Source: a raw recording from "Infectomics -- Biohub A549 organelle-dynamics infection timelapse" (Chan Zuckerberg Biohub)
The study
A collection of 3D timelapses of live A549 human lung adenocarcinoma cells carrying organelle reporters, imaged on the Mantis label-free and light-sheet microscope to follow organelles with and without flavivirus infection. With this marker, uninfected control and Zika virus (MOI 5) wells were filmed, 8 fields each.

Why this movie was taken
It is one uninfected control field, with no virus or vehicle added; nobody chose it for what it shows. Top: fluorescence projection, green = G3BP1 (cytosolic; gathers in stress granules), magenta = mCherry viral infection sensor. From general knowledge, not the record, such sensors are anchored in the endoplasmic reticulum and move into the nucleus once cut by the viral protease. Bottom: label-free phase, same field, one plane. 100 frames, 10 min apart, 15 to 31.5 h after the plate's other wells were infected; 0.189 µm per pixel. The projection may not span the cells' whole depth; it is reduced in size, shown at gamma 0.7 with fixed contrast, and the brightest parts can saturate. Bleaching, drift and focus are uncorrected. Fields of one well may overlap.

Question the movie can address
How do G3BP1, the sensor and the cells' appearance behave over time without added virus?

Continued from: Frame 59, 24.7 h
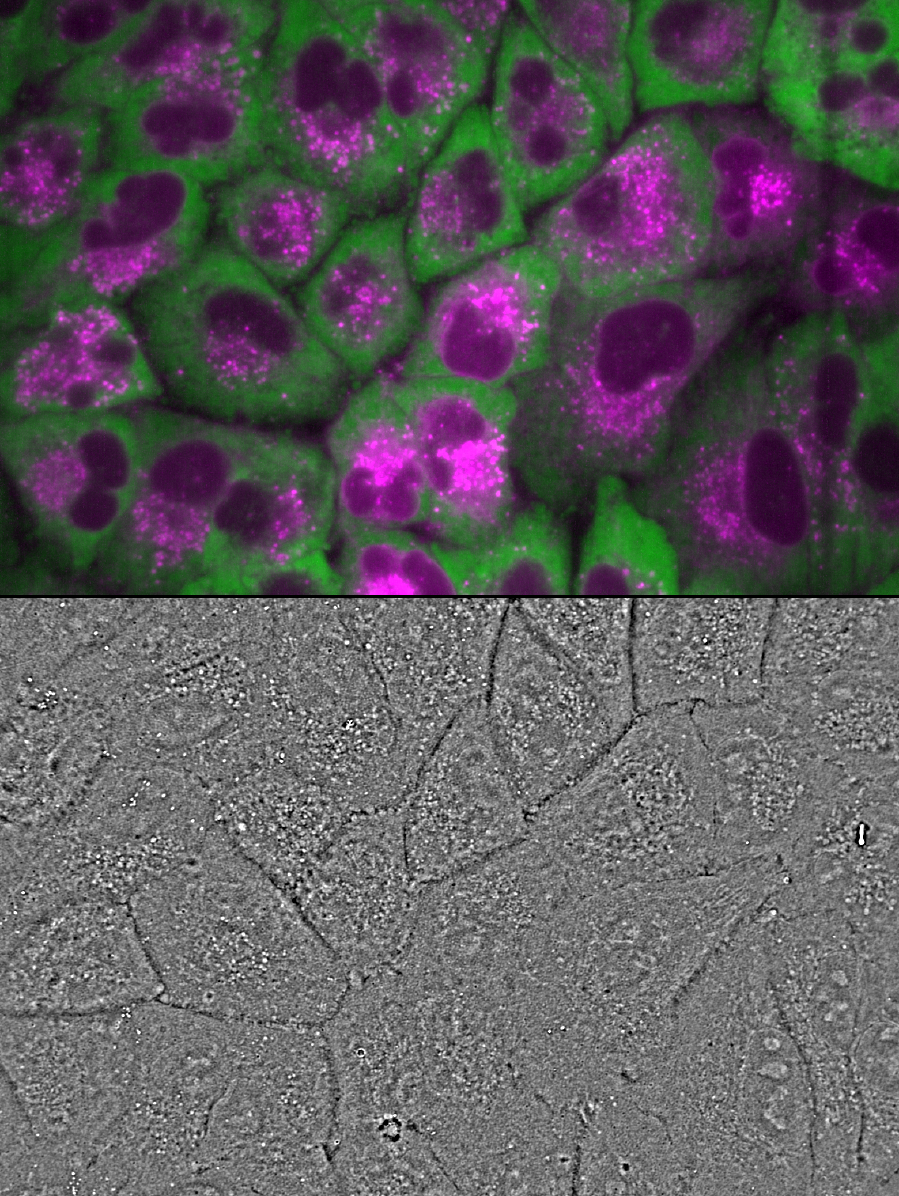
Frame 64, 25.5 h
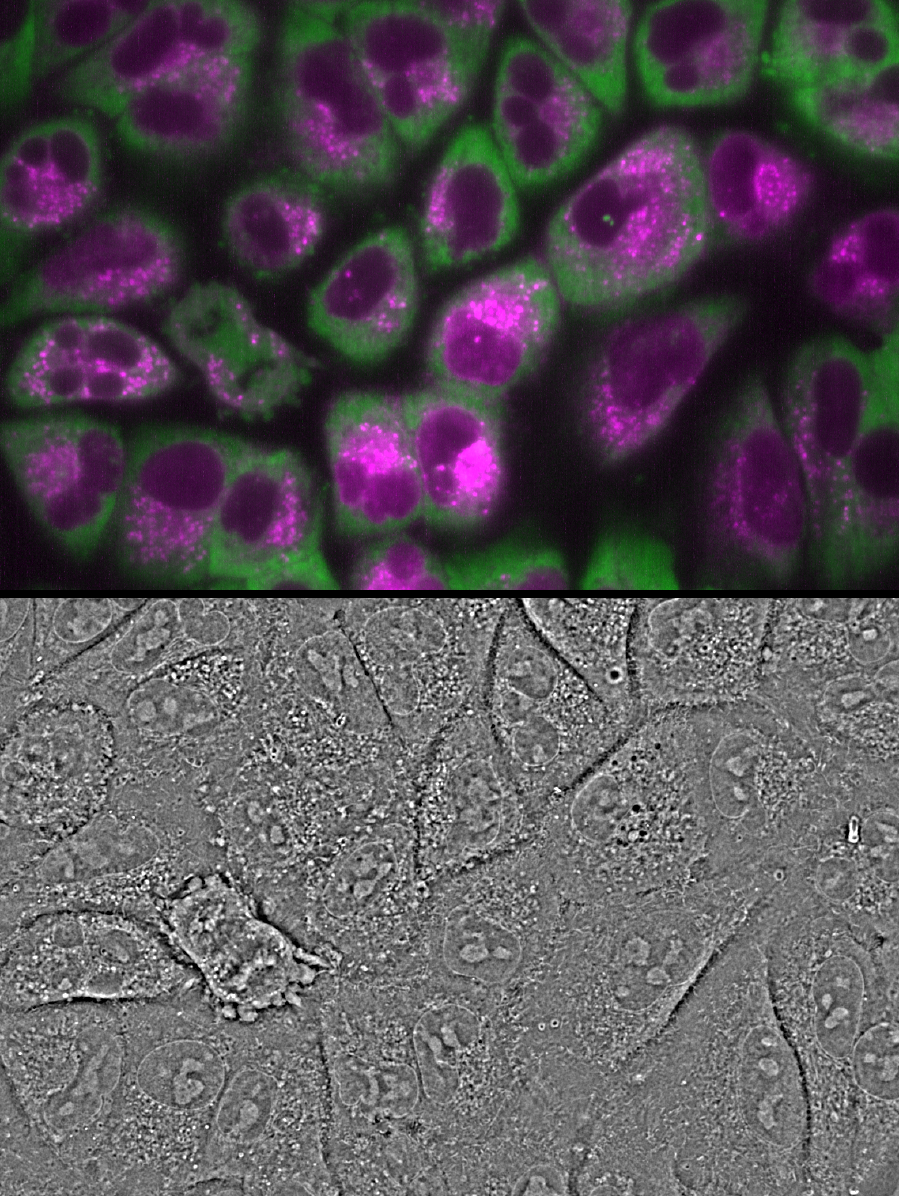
The flat cell at left centre has gone from interphase to anaphase in about half an hour, matching the pace of its neighbours. Its nucleus is still visible at 25.0 h. By 25.2 h the cell has rounded, G3BP1 has entered the former nuclear area, and radiating strands, probably retraction fibres, cross the vacated footprint. It compacts further by 25.3 h, then elongates by 25.5 h with two dark zones toward opposite ends, probably separated chromosome sets. G3BP1 fills the space between them, and its marginal protrusions match blebs in phase. Sensor vesicles lie mainly in strips flanking the midzone rather than at the poles, so their later mirror clustering may require post-mitotic transport. Two separate daughters are not yet evident.

The multinucleate neighbour's border sharpens, perhaps as it thickens or begins rounding, but its nuclei persist. A large rise in focus explains most other gaps. At this height the right-central nucleus holds two G3BP1 specks about twice as bright as its cytoplasm. They carry little sensor, although the cleft in the same nucleus is lined by it, so they are probably concentrated G3BP1 rather than folded-in cytoplasm. No scattered granules or clear sensor cleavage appear.

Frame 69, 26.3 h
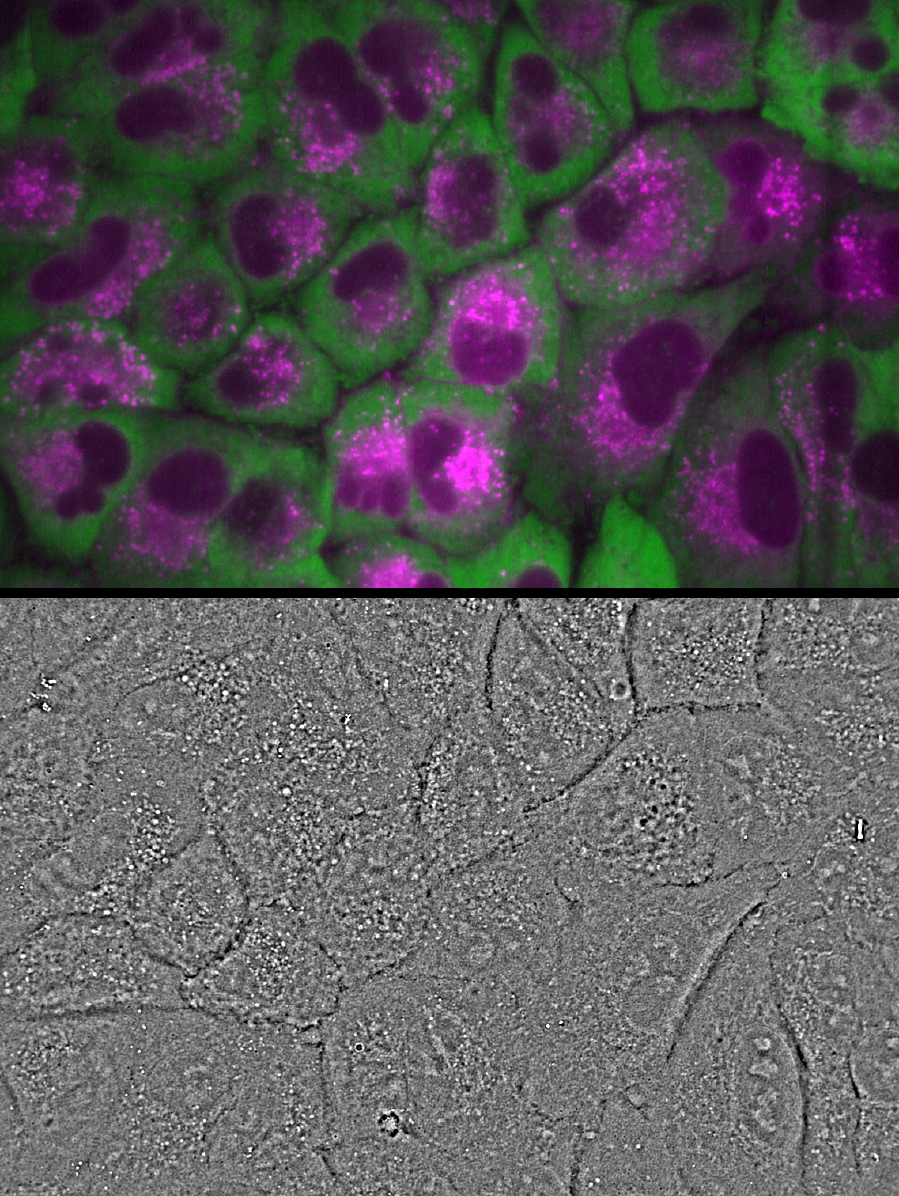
The left-centre cell has completed cytokinesis, and its daughters return to the sheet at different speeds. Two compact cells are present by 25.7 h. The lower one loses most of its dark phase border by 25.8 h, while the upper keeps a sharp, domed edge until about 26.0 h and fades by 26.2 h. The lower daughter probably rebuilt adhesions sooner, perhaps because it had more free substrate. By 26.3 h its sensor vesicles lie beside the nucleus on the side away from its sister, though at anaphase they flanked the midzone. This supports transport toward the centrosome after mitosis. In the upper daughter they remain more central.

The multinucleate neighbour kept its nuclei through 26.2 h, so its sharpened border did not herald immediate mitosis. Focus falls toward the base, refilling the gaps with lamellae. The right-central nucleus's G3BP1 specks stay brighter than the cytoplasm until 26.2 h and vanish with that drop, so they occupy a limited height, whatever they are. No scattered granules form, and nuclei still exclude most sensor.

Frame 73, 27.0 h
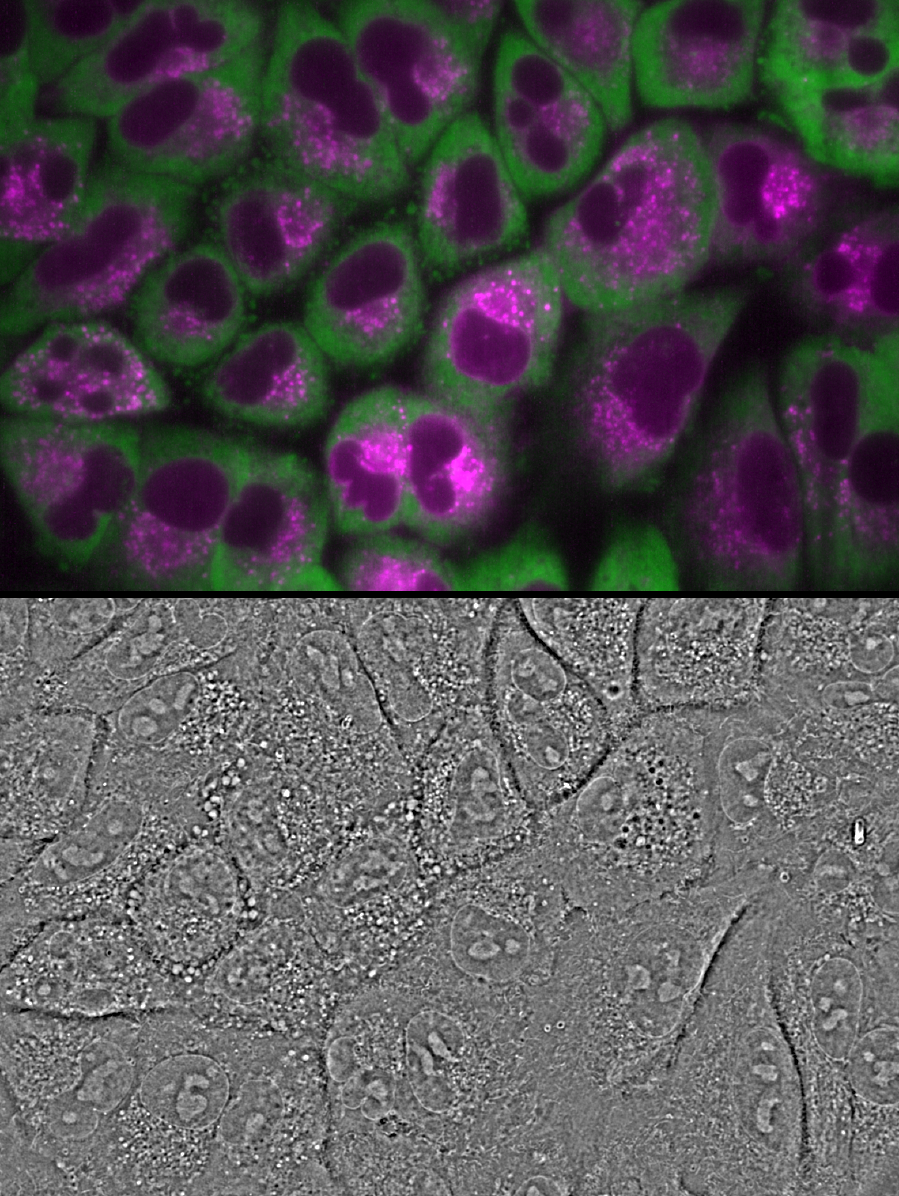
The sheet spends these forty minutes in interphase: no cell visibly rounds or divides, and the multinucleate cell keeps its separate nuclei. Most of the new detail, including the gaps, comes from focus rising by 26.5 h.

At this height, small G3BP1-containing beads line the gaps around the central and left-central cells, where phase shows rows of droplets along the borders. They lie outside the cell bodies, so they are probably cytosol-filled blebs or short protrusions rather than stress granules. Unlike the mitotic blebs, they surround interphase cells and persist to 27.0 h. Mild surface stress is possible, but cytoplasmic G3BP1 stays smooth.

The G3BP1 specks in the right-central nucleus return with the higher focus, slightly brighter than the cytoplasm from 26.5 to 26.8 h and dimmer by 27.0 h, when small focus changes could explain the difference. The nucleus is notched in this view, but the notch alone does not account for the specks' brightness.

In the left cell of the sensor-rich pair, the lobed nucleus tilts while vesicles settle against the side facing its neighbour, so nucleus and microtubule-organizing centre probably keep reorienting after division. Sensor cleavage is still not evident.

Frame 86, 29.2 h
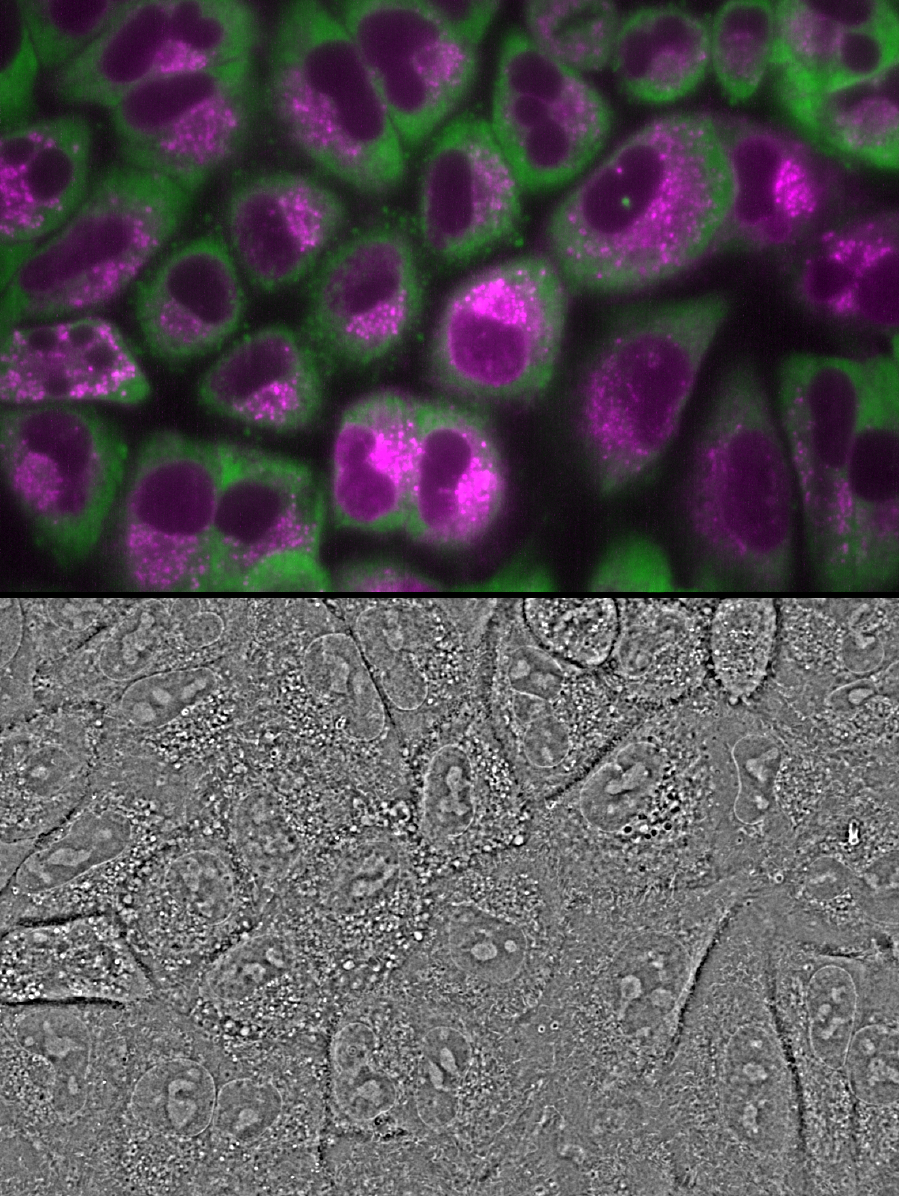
The sheet resumes dividing after its quiet spell. A flat cell at the upper right pulls in its corners by 27.7 h while its nucleus is still clear, is a sphere without one by 27.8 h, and is two cells with blebbing margins by 28.3 h. The left daughter respreads by 29.2 h while its sister stays compact, again showing unequal recovery. Their left-hand neighbour has now rounded, with a dimmer body and no clear oval nucleus, so it is probably entering mitosis; no furrow is visible.

The right-central nucleus's G3BP1 speck persists and grows in contrast, reaching nearly three times the cytoplasm at 29.2 h. Better focus may contribute, but folded-in cytoplasm could not outshine its source, so a G3BP1-rich inclusion in or pressed against the nucleus is likely.

The multinucleate cell contracts behind a sharp border but keeps its nuclei. Of three strong sensor expressers, two show nuclei brighter by roughly a third since 27.0 h, while the third does not change. Both had been about as bright at 25.5 h, so this is probably uncut background or out-of-focus light; without virus, cleavage is unlikely. Cytoplasmic stress granules remain absent.

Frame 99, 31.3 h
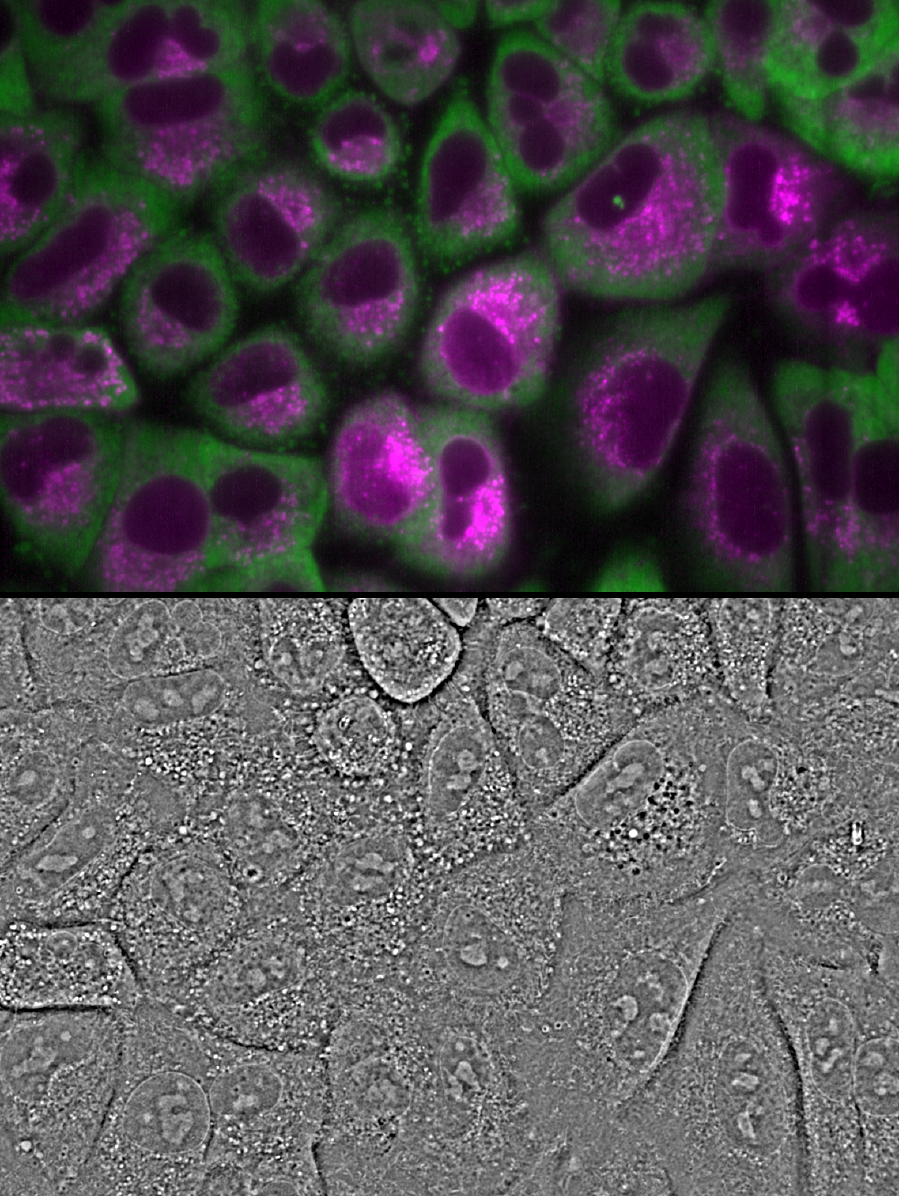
Division continues along the upper edge. The cell rounded at 29.2 h is cleaving at 29.5 h, and by 29.7 h a compact daughter with a new nucleus sits at the field edge. Next, a flat cell that still has a nucleus at 29.7 h is a sharp-edged oval without one at 29.8 h and is two daughters with blebbing margins by 30.3 h. Their nuclei again exclude G3BP1 by 30.7 h, and vesicles gather on the sides facing away from each other; by 31.3 h the upper daughter has largely rejoined the sheet while the lower stays compact. Its right-hand neighbour keeps its nucleus until 31.2 h, then within ten minutes rounds and loses it, probably through envelope breakdown.

The right-central cell continues to carry many round inclusions beside its nucleus, probably lipid droplets or vacuoles, without visible distress. Its bright nuclear G3BP1 speck persists, its nature unresolved. The multinucleate cell still has not entered mitosis.

In the left cell of the sensor-rich pair, vesicles increasingly overlie the nucleus, so its added signal need not mean cleavage. Without virus, cytoplasmic G3BP1 remains free of stress granules through repeated divisions, and marginal beads stay outside the cell bodies.

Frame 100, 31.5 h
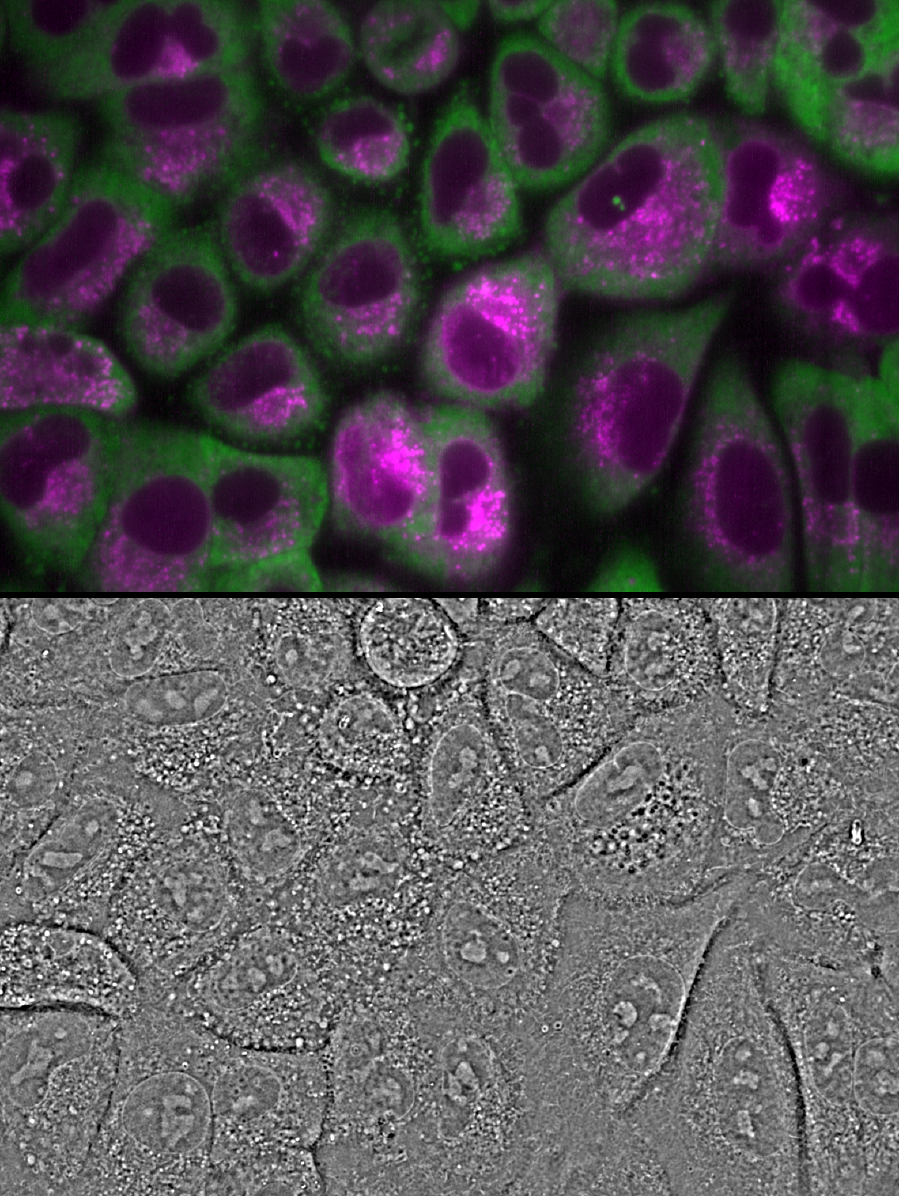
The upper-edge cell that had just lost its nucleus has moved further into mitosis. In ten minutes it drew in its remaining corner and went from an oval to a nearly perfect sphere, probably as cortical tension and swelling peaked. Its sensor vesicles are pushed toward the sides of a sensor-poor, G3BP1-containing band, probably the spindle and chromosomes around metaphase. No furrow is visible, so the movie ends before this division can be confirmed.

The multinucleate cell arches its upper border, but at least two of its dark nuclear bodies still show and one keeps a clear outline in phase, so it has not visibly entered mitosis; vesicles overlying the nuclei probably hide the others. The right-central cell's nuclear G3BP1 signal appears as two neighbouring specks, as it has before.

The sheet ends still dividing, with cytoplasmic G3BP1 free of scattered granules and most nuclei darker than their sensor clusters. Growth, crowding and imaging alone have therefore triggered neither readout visibly here, although small granules outside the sampled depth could be missed.

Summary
This A549 sheet keeps proliferating while both reporters stay largely at rest. G3BP1 remains dispersed in cytosol, as expected while translation runs normally. The sensor stays mainly outside nuclei, largely in perinuclear puncta that are probably lysosomes or late endosomes. One cell after another pulls in its lamellae, rounds up and divides: a first at 15.7 to 16.0 h, then at least twelve more from 18.3 h onward. Examples are a cell with a rosette of nuclear bodies (18.3 to 19.2 h), a G3BP1-poor cell (19.5 to 20.0 h), a central sensor-rich cell (21.5 to 22.0 h) and a left-centre cell (25.2 to 25.7 h). Most go from their last visible nucleus to furrowing or two daughters in about half an hour to an hour. Once the envelope is lost, G3BP1 enters the former nuclear area and fills the anaphase midzone; the re-formed nuclei exclude it again. Daughters respread unevenly, probably as cortical tension falls and adhesions rebuild. No divisions were visible from 26.3 to 27.0 h, and mitoses resumed by 27.8 h. One cell ends as a sphere at 31.5 h, probably near metaphase. No cell death was identified.

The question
The movie answers it partly, and well for obvious changes. Without virus, spread cells show smooth G3BP1 without scattered stress granules at 19.5, 21.5, 25.5 and 31.5 h, and rounding cells do too. Most nuclei stay darker than their sensor clusters. Both reporters can respond: in an infected well of the same experiment many nuclei outshine their surroundings and bright G3BP1 dots scatter through the cytoplasm. Related ER-anchored reporters likewise enter nuclei during infection but not in mock cells (PMC9640912). Modest nuclear brightening in strong expressers here comes and goes, so it is probably uncut sensor or out-of-focus light. Cell appearance changes mainly through division and respreading, although marginal G3BP1 beads and phase-visible granularity are more prominent late. Blur at 15.0 h, repeated focus shifts and limited depth could hide small granules or distort intensity trends, and one field cannot represent all controls.

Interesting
First, a right-central nucleus carries G3BP1 specks, faint at 21.3 h, about twice as bright as the cytoplasm at 25.5 h and about three times at 31.5 h. Folded-in cytoplasm alone could not do that; a G3BP1-rich inclusion in or pressed against the nucleus is likely. The same cell accumulates round inclusions, perhaps lipid droplets or vacuoles. Both are fairly certain, any link is not. Confocal stacks with lamin, RNA and lipid stains would help.

Second, sensor vesicles often mirror each other across sister cells after division (22.2, 24.3 h), though at 25.5 h they flanked the midzone. Centrosome-directed transport is likely but unproven, as is lysosomal identity. LysoTracker, a centrosome marker and dynein inhibition would test both.

Third, the cell with a rosette of nuclear bodies split into two daughters with one main nucleus each, and these nuclei became lobed again by 19.5 h, whereas another multinucleate cell showed no mitosis. Lobes of a single genome, rebuilt after each division, fit this at least as well as clustered extra centrosomes; confidence is low. Chromatin, lamin and centrosome labels would decide.

